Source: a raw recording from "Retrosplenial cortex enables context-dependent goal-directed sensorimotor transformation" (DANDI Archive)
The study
Thirsty head-fixed mice lick for water within 1 s of a brief single-whisker deflection, rewarded in only one of two alternating background noises; licking after a tone is always rewarded. The authors ask how context changes cortical activity flow from sensation to movement.

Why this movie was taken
One of many sessions, a calcium-insensitive control with a blue laser aimed at one site per trial. Awake mouse PB198, probably without ChR2; marker inferred as tdTomato (file says GFP, 488 nm). Brightness changes reflect blood, movement or stray light, not calcium. Widefield dF/F of left dorsal cortex through the skull, no single cells; anterior right, lateral up, midline along the bottom; top right corner outside the brain. Pixels 27.8 µm before 2x enlargement. Four 5 s trials joined without pauses (jumps at 5, 10, 15 s); 0.1 s per frame, 5 raw frames averaged; 25th percentile subtracted; -3.3% black, +5.8% white; no haemodynamic, motion or bleaching correction. Pink noise (whisker unrewarded). Whisker deflections 1, 6, 16 s; no stimulus at 11 s. Laser 1-2 and 16-17 s just off the left edge, 6-7 s at x 61%, y 17% (from top left), 11-12 s at x 83%, y 60%. First licks ~2.0 and ~6.9 s, no water; other movements unlisted.

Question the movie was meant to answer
Without a calcium signal, does brightness change around whisker, laser or licking, and where and when?

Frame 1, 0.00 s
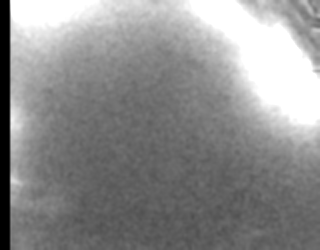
This is the left dorsal cortex of an awake, thirsty mouse, seen through the skull from the midline out to the lateral edge. In mice generally, a whisker deflection reaches barrel cortex through brainstem and thalamus within tens of milliseconds, then recruits secondary somatosensory and whisker motor areas. Anterolateral and tongue-jaw motor cortex help drive licking. In a related task, context gates this step, with secondary whisker motor cortex as a key node (PMC13346651); here pink noise means that whisker touch earns no water. This mouse's inferred tdTomato fills cells but does not report calcium, so spiking itself should be invisible. What remains is blood, whose haemoglobin absorbs light and whose volume rises over a second or so after neurons fire, plus tissue movement and stray light. The blue laser should silence nothing directly if ChR2 is absent.

One second before the first deflection, the central and medial cortex is fairly even and near its baseline, with no focus over any sensory or motor area. The anterolateral margin and posterolateral corner already exceed the display range, so neither touch nor the scheduled laser can explain them. Zero at each place is set by the dimmest quarter of the clip, so a bright border may be the tissue's ordinary resting state rather than an event. Stray light or movement at the edge of the preparation, or a spontaneous blood-volume change, could also contribute. One frame cannot separate these.

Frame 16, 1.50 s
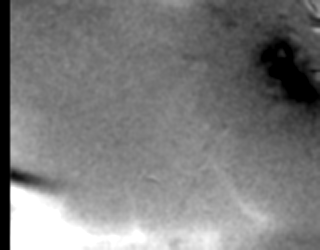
The animal most likely makes an abrupt movement that begins by 1.2 s, within 0.2 s of touch and laser and about 0.8 s before its first lick, and the head or brain shifts slightly under the skull. At 1.2 s the posterior streak has flipped from bright to dark and the posteromedial cortex starts to brighten along the midline. By 1.5 s the anterolateral margin has gone from above range to below it, and fine lines, probably vessel or suture edges, have emerged anteromedially. Opposite changes at opposite borders fit displacement or a lighting change better than neurons or blood: haemoglobin signals usually build over a second or so and would centre on active cortex. In a related task, mice begin whisking about 30 ms after a whisker touch and open the jaw about 0.1 s after it (PMC13346651), so a face movement fits this delay.

Barrel cortex shows no separate focus after the deflection, and the mild central brightening has been building since about 0.4 s. A shorter movement probably came before any stimulus: at 0.2-0.3 s the posterior streak darkened, and central and medial cortex dimmed by 1-2%, then recovered over the next half second. Touch is therefore not required for the rear to move. No separate laser mark is visible, though scattered light could add to the posterior glow.

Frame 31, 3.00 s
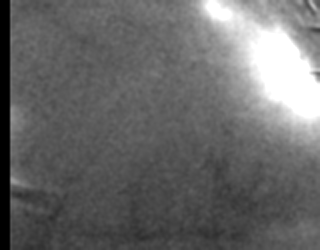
The mouse is probably moving its jaw, face or body repeatedly around its first lick, straining the head or shifting the light at the preparation's edge. In two-photon imaging, too, licking and chewing are among the strongest drivers of brain movement (PMC12119086). By 1.7 s, about 0.3 s before that lick at about 2.0 s, lateral and anterolateral cortex drop below range; they stay dark through 2.4 s and partly recover at 2.5 s. The anterolateral margin then flips above range between 2.8 and 3.0 s. Blood volume cannot readily reverse that fast, and the fine vessel-like edges sharpen and fade along with the swings, as displacement or added stray light would predict.

The posteromedial glow outlasts the laser's end at 2.0 s, fades sharply between 2.2 and 2.4 s while the posterior edge brightens, and partly returns at 2.7-2.8 s. The scattered laser light I suggested earlier is therefore now an unlikely source.

No separate barrel focus emerges, though the lateral swings could hide a small blood response. Faint anteromedial dimming at 3.0 s could be blood or movement. In a calcium-reporting mouse, such swings over tongue-jaw cortex could pass for lick-related activity.

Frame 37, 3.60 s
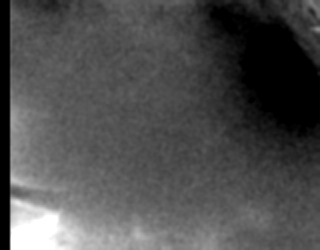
The mouse probably keeps moving about a second after its unrewarded first lick, jolting the head or shifting the stray light in more than one way. With no whisker stimulus and the laser off since 2.0 s, neither can directly drive these swings. The posterior edge drops below range at 3.2-3.3 s and turns bright by 3.4 s while the anterolateral margin stays bright. That margin then collapses from bright to dark between 3.4 and 3.6 s as the posteromedial corner brightens. Because the borders do not switch together, one simple sideways shift cannot explain them; tilt or changing light must probably contribute.

The anteromedial dimming sharpens into vessel-like lines at 3.1 s and is gone by 3.2 s, so the blood-volume explanation I left open for it now looks unlikely. Central cortex brightens mildly with the margin and fades again, leaving no lasting barrel focus two seconds after touch. A small, slow blood response could still be hidden. Whether this is licking, grooming or a body movement is unknown.

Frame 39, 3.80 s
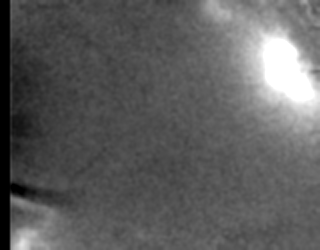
The mouse's movement apparently reverses or lets up, and the head or the light at its edge swings back within 0.2 s. Anterolateral cortex climbs from below range to near baseline by 3.7 s and above range by 3.8 s, completing a bright-dark-bright cycle since 3.4 s. Neither a blood-volume response nor bleaching could readily make this rebound, and no whisker stimulus or laser is on.

The posteromedial glow mostly collapses by 3.7 s, then barely changes while the anterolateral patch surges, so the two borders again do not move as a simple seesaw. Both the dark and bright patches end sharply at the outer brain border but fade gradually into cortex, as changing light entering at the edge and scattering through tissue would.

Mice typically lick at about 6-8 Hz, too fast to follow at 0.1 s per frame, so this apparent cycle could be undersampled licking or a slower movement. Central cortex stays nearly even, with no barrel focus.

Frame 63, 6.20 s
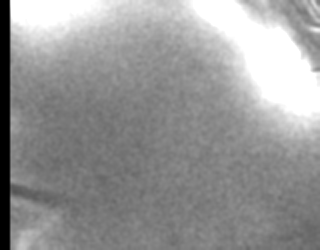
The mouse probably settles into a steadier posture at the front while the rear stays displaced, then shifts again just after the second whisker deflection. Between 3.8 and 4.2 s the anterolateral margin broadens above range and posterolateral cortex brightens. The posterior edge and streak stay dark until 4.9 s, so this is not a full return. Between about 4 and 4.9 s barrel and medial cortex brighten slowly by about 1%, while the saturated anterolateral area shrinks by about a quarter. Falling blood volume could brighten cortex at this pace, but relaxing head position or lighting is at least as likely, since the lateral margin changes too. The change across 5.0 s cannot be read as behaviour because a new trial begins there.

From 5.0 to 6.1 s everything is nearly steady and resembles the opening frame, so the bright margins may mark quiet posture, with the earlier dark swings as excursions from it. By 6.2 s the posterior streak has flipped from bright to dark and the posteromedial corner brightens. This comes within 0.2 s of touch, as in the first trial, and a reversal at a sharp edge fits a small displacement from a face or body movement. Touch and laser both start at 6.0 s, so their roles cannot be separated by timing. The laser's lateral target shows no discrete spot and barrel cortex no focus.

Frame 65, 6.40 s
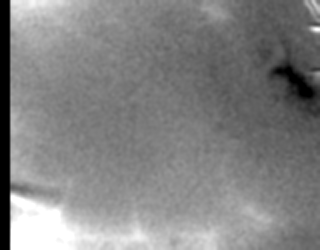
The mouse probably makes the abrupt movement that the posterior streak began to betray at 6.2 s, shifting the head or edge lighting about half a second before its first lick. The anterolateral margin shrinks to two bright islands by 6.3 s, then falls below range by 6.4 s. Meanwhile the posterolateral corner dims and posteromedial cortex brightens along the midline. The irregular, branched dark core suggests fixed tissue or vessel edges being displaced; a blood-volume response would hardly reverse this fast.

This reversal resembles that at 1.2-1.5 s, also within half a second of whisker deflection and before licking, although the laser now has a different target. That recurrence makes a touch-evoked startle or lick preparation more plausible, but two trials with both touch and laser cannot separate them. The laser-targeted lateral cortex dims with the margin instead of gaining a spot, against direct laser spill there. Barrel cortex still shows no separate focus, though a small blood response could be hidden.

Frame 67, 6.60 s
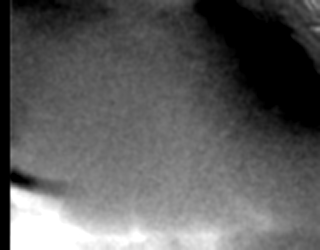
The mouse probably enters a second, stronger phase of movement about 0.3 s before its first lick, perhaps opening its jaw or bracing its body, and the whole lateral side loses light. Until 6.5 s the change is modest: the anterolateral dark core grows a little and the posteromedial glow spreads. Then, within 0.1 s, the anterolateral margin falls below range in a broad band and the posterolateral corner flips from bright to dark. The posteromedial glow shrinks slightly, so the borders again do not simply mirror each other.

A similar lateral collapse was complete by 1.7 s, also about 0.3 s before a first lick, which strengthens the link to lick preparation; both trials also had touch and laser, so it is not proven. Central cortex dims too, in a gradient from the lateral edge, without a barrel focus. Touch-evoked blood could begin darkening cortex by now, but this abrupt, edge-weighted drop looks like lost stray light or tilt. The laser command has not changed since 6.0 s.

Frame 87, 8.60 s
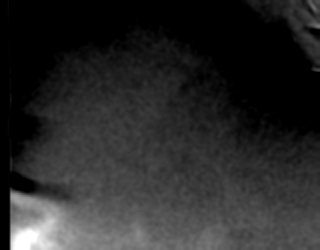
The mouse probably holds an altered posture through its first lick, partly relaxes, then moves again. Darkness covers the whole lateral margin, including the posterolateral corner, by 6.7 s, and spreads to the posterior edge by 6.9 s, near the lick. Fine vessel-like edges then show in central cortex, supporting real tissue displacement or added light. This state and the posteromedial glow both outlast the laser's end at 7.0 s, so laser light sustains neither.

By 7.6 s the posterior edge and its streak have turned bright while the glow fades. Anterolateral cortex reaches only near baseline, at 8.3 s and briefly, without its quiet-posture brightness. By 8.5 s the lateral collapse, dark posterior edge and posteromedial glow are back together, too fast for blood.

Central and anteromedial cortex is dimmer at 8.3 s than before touch, by about 1.6% over barrel and whisker motor cortex. Such dimming, over a second after touch and licking, could include rising blood volume, since haemoglobin absorbs the light. However, it is part of a gradient that deepens steadily toward the anterolateral margin, with no barrel focus, so lost light or altered posture is the simpler explanation.

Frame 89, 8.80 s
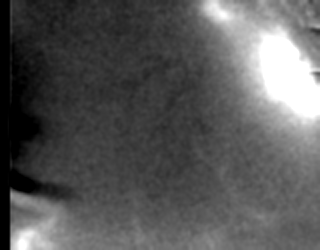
The mouse probably makes a quick movement of the jaw, face or body, changing the light at the front of the preparation while the rear of the head stays nearly still. Within 0.2 s anterolateral cortex climbs from below range, through near baseline at 8.7 s, to above range. No touch or laser is on, and blood volume could not readily drive so fast a reversal.

The posterior streak stays dark and the posteromedial glow only shrinks slightly, while darkness lifts from most of the lateral edge but lingers posterolaterally. The lateral collapse and dark posterior edge that returned together at 8.5 s therefore separate here, so one rigid head shift cannot explain both. A local light change near the face, perhaps with slight tilt, fits better.

Barrel cortex stays dim, rising by only about 0.3%, but tongue-jaw sensory cortex, nearer the margin, brightens by about 1.3% in the same 0.2 s. The margin's light therefore spreads well into cortex. The persistent dimness farther in could hide a slow rise in blood volume, yet a lasting posture-related lighting change would look the same.

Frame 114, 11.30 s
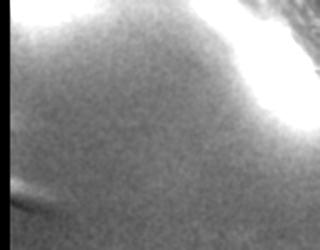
The mouse probably relaxes its face while keeping a shifted head position, then begins the next trial in a quiet posture. From 8.8 to 9.2 s the lateral margin regains light and central cortex brightens with it. Barrel cortex gains about 0.7% by then and another 0.9% by 9.9 s, as posterolateral cortex also continues to recover. That shared recovery weakens a blood-volume explanation for the central dimming, although falling blood volume could contribute. The dark posterior streak, bright posteromedial corner and vessel-like lines persist through 9.9 s, suggesting that some displacement outlasts the lighting change.

The different state at 10.0 s belongs to a new trial, so the jump is not behaviour. It resembles the pre-stimulus states of the earlier trials, supporting quiet posture as their common source.

With no whisker touch, 0.3 s of laser over anterolateral motor cortex produces no margin reversal, and the posterior edge stays steady. Cortex beside the target brightens by only 0.1-0.3% over its surroundings, probably a faint spill of laser light. This favours touch over laser as the trigger of the earlier jolts, but one trial with a different laser target cannot settle it, and a later response remains possible.

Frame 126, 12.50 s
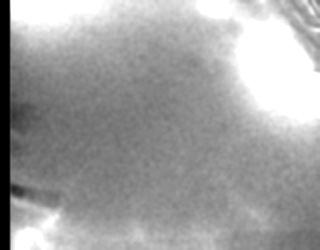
The mouse probably stays still through the full second of laser, then makes a spontaneous movement that shifts the head or its optics 0.4 s after the laser ends. Beside the laser target in anterolateral motor cortex, a faint brightening of about 0.2% lasts while the light is on and fades within 0.2-0.3 s of its end at 12.0 s. It is too small to pick out in single frames and lies against the bright margin, but its timing fits laser light leaking into the image. The anterolateral margin otherwise holds steady, while the posterior edge slowly darkens by under 1%.

The posterior streak softens slightly by 12.3 s. By 12.4 s its bright and dark sides have swapped and posteromedial cortex glows; by 12.5 s faint lines show anteromedially and the anterolateral bright band is notched. Such sharp edge reversals fit displacement, and the central brightening with them is too abrupt for blood volume.

This resembles the earlier jolts, yet has no touch and no listed lick. Touch is therefore not required, which weakens my touch-over-laser argument; spontaneous movement suffices, although a delayed reaction to the laser's light remains possible. Lateral cortex has not gone dark, so the light loss seen before the earlier licks is absent so far.

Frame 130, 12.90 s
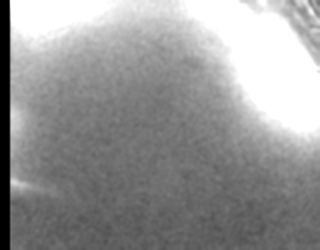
The mouse's spontaneous jolt is over almost at once: after about 0.2 s the head or brain springs back, overshoots slightly and then shifts once more. At 12.6 s the posteromedial glow disappears and the posterior streak turns bright again. By 12.7 s posteromedial cortex is as dim as at its darkest before the jolt, with a dark line beside the bright streak that persists at 12.8 s and fades by 12.9 s. This rebound fits a small displacement swinging past rest, or a second small movement, and is too fast for blood.

Central cortex dims with the overshoot, but by 12.9 s it is about 0.6% brighter than before the jolt and the posterior edge nearly 3% brighter. The head has therefore probably come to rest in a slightly different position, and even this broad central change may follow position or lighting. The anterolateral margin stays bright and widens as its notch fills.

With no listed lick, lateral cortex never goes dark. This suggests that the posterior jolt and lateral light loss have separable causes, with the latter perhaps tied to jaw or face movement. One trial cannot prove that link. The laser has been off since 12.0 s.

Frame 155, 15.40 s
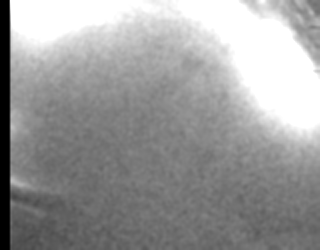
The mouse is probably sitting quietly after its spontaneous jolt, and its head or lighting drifts slowly. The anterolateral margin stays above range throughout with no dark reversal, and no whisker stimulus or laser is on. The dark band beside the bright posterior streak deepens only in brief dips, such as at 14.2 and 14.8 s, on top of a slow dimming of the posterior edge. In these quiet stretches the rear of the head dips about every 0.6-0.8 s, which could reflect slow breathing or small postural movements, though 0.1 s frames could alias a faster rhythm.

Barrel and lateral cortex dim by about 0.6-0.7% between 13.2 and 14.6 s. This starts about a second after the jolt, as a rise in blood volume might. However, the dimming runs in a gradient from the posterolateral side, without a barrel focus, and the saturated areas at both lateral margins shrink at the same time. Slow lighting or posture drift is therefore equally likely.

From 15.0 s a new trial is running, so the broader posterolateral brightness there is not a continuous change. Before its touch, bright margins recur for a fourth time, strengthening their link to quiet posture. The double-edged dark streak, however, shows that the head's resting position differs slightly.

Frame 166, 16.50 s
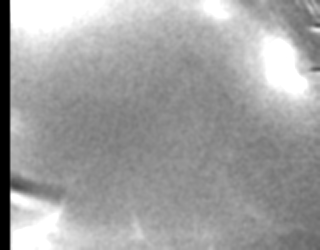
The mouse sits quietly through the first 0.3 s of touch and laser, then probably makes another abrupt movement that displaces the head or its optics. The bright margins and double-edged posterior streak hold nearly steady from 15.4 to 16.2 s, so neither stimulus leaves an immediate mark. The streak softens slightly by 16.3 s. By 16.4 s posteromedial cortex brightens, the streak flips and the anterolateral margin has shrunk to two bright islands, much as at 6.3 s. At 16.5 s the posteromedial glow has a sharp edge and fine vessel- or suture-like lines appear medially.

All three touch trials now show this jolt, beginning about 0.2, 0.2 and 0.4 s after touch, against 1.4 s after laser onset without touch, so a touch-evoked movement regains support. Yet this trial has no listed lick, so the jolt need not lead to one. Its delay is also too long for a classic startle reflex, which takes tens of milliseconds. Whisking, jaw or body movement is likelier than startle: in a related task jaw opening follows touch by about 0.1 s and tongue protrusion by about 0.2 s (PMC13346651). Central cortex brightens diffusely with the jolt, without a barrel focus.

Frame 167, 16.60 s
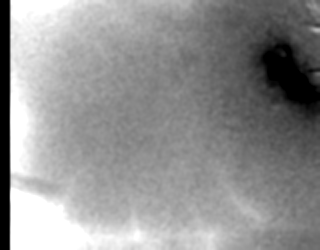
The mouse probably carries its movement into a stronger phase, perhaps of the face or jaw, displacing the head or changing the light at its edge. Within 0.1 s, the anterolateral patch flips from above range to below it, while the bright island farther back along the lateral edge fades. Posteromedial cortex and the posterior edge brighten, and an oblique vessel- or suture-like line sharpens anteromedially. The dark patch has a lobed outline and largely overlies the earlier bright one, so the same fixed structure probably changes sign; blood could not reverse so fast.

This resembles 6.4 s, yet no lick is listed. Anterolateral light loss therefore need not mean licking, which weakens my earlier link, although a jaw movement without a detected lick remains possible. The posterolateral corner shrinks but stays bright, so the broad lateral collapse is absent so far.

The laser has been on since 16.0 s, so it cannot alone time this change, though displaced tissue might scatter its light posteriorly. The change runs as a gradient across the hemisphere: medial cortex brightens, tongue-jaw motor cortex dims by about 1.2%, and barrel cortex between them hardly changes. Barrel cortex therefore shows neither a touch-related focus nor blood-like darkening.

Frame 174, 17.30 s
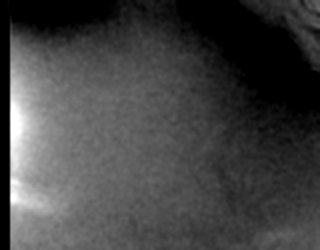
The mouse probably goes on to a full movement of the face, jaw or body without a listed lick, then changes head position. Between 16.7 and 16.8 s, lateral cortex falls below range along most of its margin, and the darkness spreads inward until about 17.1 s. All three touch trials now show this collapse within 0.8 s, so it cannot mark licking itself, as I suspected after the jolt without touch; a suppressed or undetected lick attempt remains possible.

From 17.1 to 17.2 s the posteromedial glow vanishes and the posterior streak turns bright. The oblique anteromedial line is now dark instead of bright, as displacement would predict. A bright focus at the posterior edge, nearest the laser target, persists and strengthens after the laser ends at 17.0 s, so laser light does not sustain it.

Central cortex dims mostly with the lateral drop, without a barrel focus. Anteromedial cortex keeps darkening to 17.3 s; rising blood volume could contribute, but displacement confounds it.

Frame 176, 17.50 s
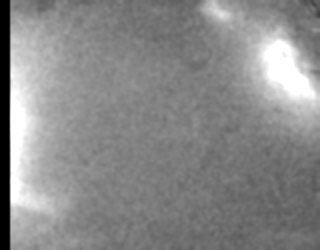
The mouse probably ends or reverses its face, jaw or body movement, so the head or its lighting swings back within 0.2 s. Anterolateral cortex climbs from far below range, through near baseline at 17.4 s, to above range, and a smaller bright island returns farther back along the lateral edge. Posterolateral cortex only regains baseline, without its quiet-posture brightness, so the return is incomplete.

Central and anteromedial cortex brighten with the margin, and the oblique anteromedial line fades. The anteromedial darkening for which I allowed some rising blood volume was therefore mostly movement or lighting, since vessels could not empty that fast.

The bright posterior edge persists and extends laterally half a second after the laser ended, again arguing against laser light. The similar anterolateral rebound at 8.6-8.8 s occurred while the posterior streak stayed dark, which supports separable causes at front and rear. No barrel focus appears 1.5 s after touch.

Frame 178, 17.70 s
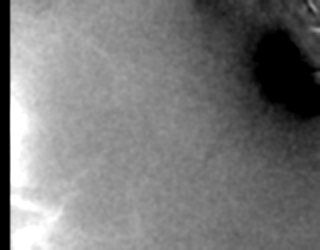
The mouse's face, jaw or body movement has not ended, as I thought it might at 17.5 s; it reverses again and displaces the head or its lighting. Within 0.1 s anterolateral cortex flips from far above range to a small dark core inside its former bright outline. By 17.7 s the core has spread, and the bright island farther back on the lateral edge has turned dark. Fine edges outside the brain change contrast too, which neither neurons nor cortical blood can explain.

The posteromedial corner regains its glow and sharp lines, recalling the earlier jolts. Central and medial cortex brighten by 17.6 s just as the margin darkens, so central brightness does not simply follow the lateral edge; here it probably follows the posterior jolt. Brightening this abrupt also argues against rising blood volume.

The laser has been off for over half a second, and barrel cortex shows no focus. Repeated swings could reflect rhythmic jaw movement or undersampled licking, but no lick is listed.

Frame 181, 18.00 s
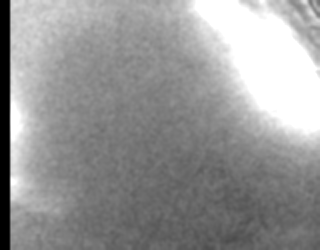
The mouse's face, jaw or body movement reaches one more extreme and then rebounds, so the head or its edge lighting swings back within 0.2 s. At 17.8 s lateral cortex loses more light, with separate dark patches at the anterolateral, lateral and posterolateral margin. The anterolateral patch is already about 3% above baseline at 17.9 s and is above range by 18.0 s, about half a second after its previous bright peak. That is slower than typical licking, although 0.1 s frames could alias faster jaw movement; no lick is listed.

The posteromedial glow fades mainly between 17.8 and 17.9 s as the margin recovers, whereas at 8.8 s the rear barely changed. Front and rear are therefore sometimes coupled, perhaps when the head tilts as the face moves.

Medial cortex dims with the glow and stays dim as the margin brightens. Rising blood volume two seconds after touch could add to this, but the drop is abrupt and has no barrel focus, so displacement or lighting probably dominates.

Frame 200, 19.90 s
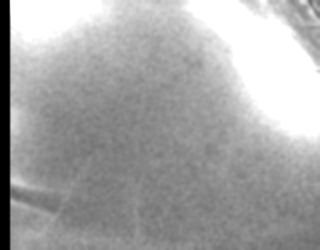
The mouse probably settles back into a quiet posture, while the light over its cortex slowly redistributes and cortical blood volume may fall after a brief rise. The fast swings stop: the anterolateral margin stays above range and posterolateral cortex regains its bright patch by 18.2 s, which later spreads. The double-edged posterior streak re-forms by 18.6 s and persists, suggesting the head returns close to its pre-touch position.

Medial cortex is darkest around 18.3-18.5 s and barrel cortex around 18.7 s, over two seconds after touch. By 19.9 s medial cortex has brightened gradually by about 1.5% and barrel cortex by over 1%. This pace fits blood better than the earlier jumps did, and the brightening partly follows vessel-like lines near the midline, where emptying veins would absorb less light. The anterolateral margin is not steady meanwhile: its saturated area shrinks by about a third after 18.5 s and the cortex just inside it dims by about 1%. Opposite trends at the lateral margin and midline are what a slow head drift or lighting change would give, and stray light would also raise dim vessels most. A slow brightening of similar pace ran from about 4 to 4.9 s, so it recurs as the mouse settles. There is no barrel focus, so movement or arousal is a likelier driver than touch alone. No laser is on, and no lick is listed.

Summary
In a mouse performing this task, touch reaches barrel cortex and then motor areas, and active cortex draws in blood over about a second. This mouse's inferred tdTomato cannot report the spiking; it reveals mainly movement, lighting and blood. In quiet posture, before each stimulus, the anterolateral and posterolateral margins stayed bright, apart from a brief rear movement at 0.2-0.3 s. This brightness is relative: the margins' zero was set by the quarter of frames in which they were dark. The mouse probably moved abruptly after each touch, beginning by 1.2, 6.2 and 16.4 s: the posteromedial cortex brightened, the posterior streak reversed and the anterolateral brightness shrank, then turned dark. Lateral cortex darkened broadly by 1.7, 6.7 and 16.8 s, before the two listed licks but also in the trial without one. Swings continued to 3.8, 9 and 18 s. Without touch, a smaller jolt came at 12.4-12.5 s, with no lateral collapse. As the mouse settled (4-4.9 and 18.3-19.9 s), medial cortex slowly brightened.

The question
Partly. Brightness does change strongly without a calcium signal, chiefly at the anterolateral, lateral and posteromedial borders, starting 0.2-0.4 s after touch and before listed licks. The changes are not lick-specific: they recur without a listed lick at 16.4-18.0 s. No separate barrel focus appears. The laser leaves at most a faint mark: about 0.2% beside its anterolateral motor target at 11.0-12.0 s, and no spot at its lateral target. Every touch here coincided with laser. In another session of this mouse, touch without laser was followed within 0.3-0.4 s by the same anterolateral collapse in two of three trials, once without a lick, so laser is not needed. A laser-only trial in a third session had a 0.1 s jolt 0.2 s after onset, so light or chance can also precede one. In another control mouse, three of four touch-plus-laser trials without licks were nearly still, so the stimuli do not force the change optically. Missing movement video and haemodynamic correction leave the sources inferred.

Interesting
1. Touch may evoke a face or body movement that need not become a lick: the jolt and lateral collapse at 16.4-16.8 s resemble those before licks. Their delays suit jaw opening (about 0.1 s) and tongue protrusion (about 0.2 s) after touch in a related task (PMC13346651). Fairly sure of the recurrence, unsure which body part moves. Test with face video, jaw EMG and separate touch-only and laser-only trials.

2. Movement may have separable front and rear components. At 8.6-8.8 s the margin rebounds while the rear barely changes; at 12.4-12.5 s the rear jolts without lateral collapse; at 17.8-18.0 s they change together. Jaw movement and head tilt could contribute differently. Fairly sure they separate, unsure of the anatomy. Test with head tracking, image registration and light shielding.

3. Barrel and medial cortex brighten by about 1-1.5% over 1-1.5 s after movement at 4-4.9 and 18.3-19.9 s, partly along vessel-like lines. Falling blood volume could do this, but the bright anterolateral area shrinks by a quarter to a third at the same time, as drifting light or posture would also predict. Low confidence in blood. Test with dual-wavelength reflectance, pupil tracking and many trials.

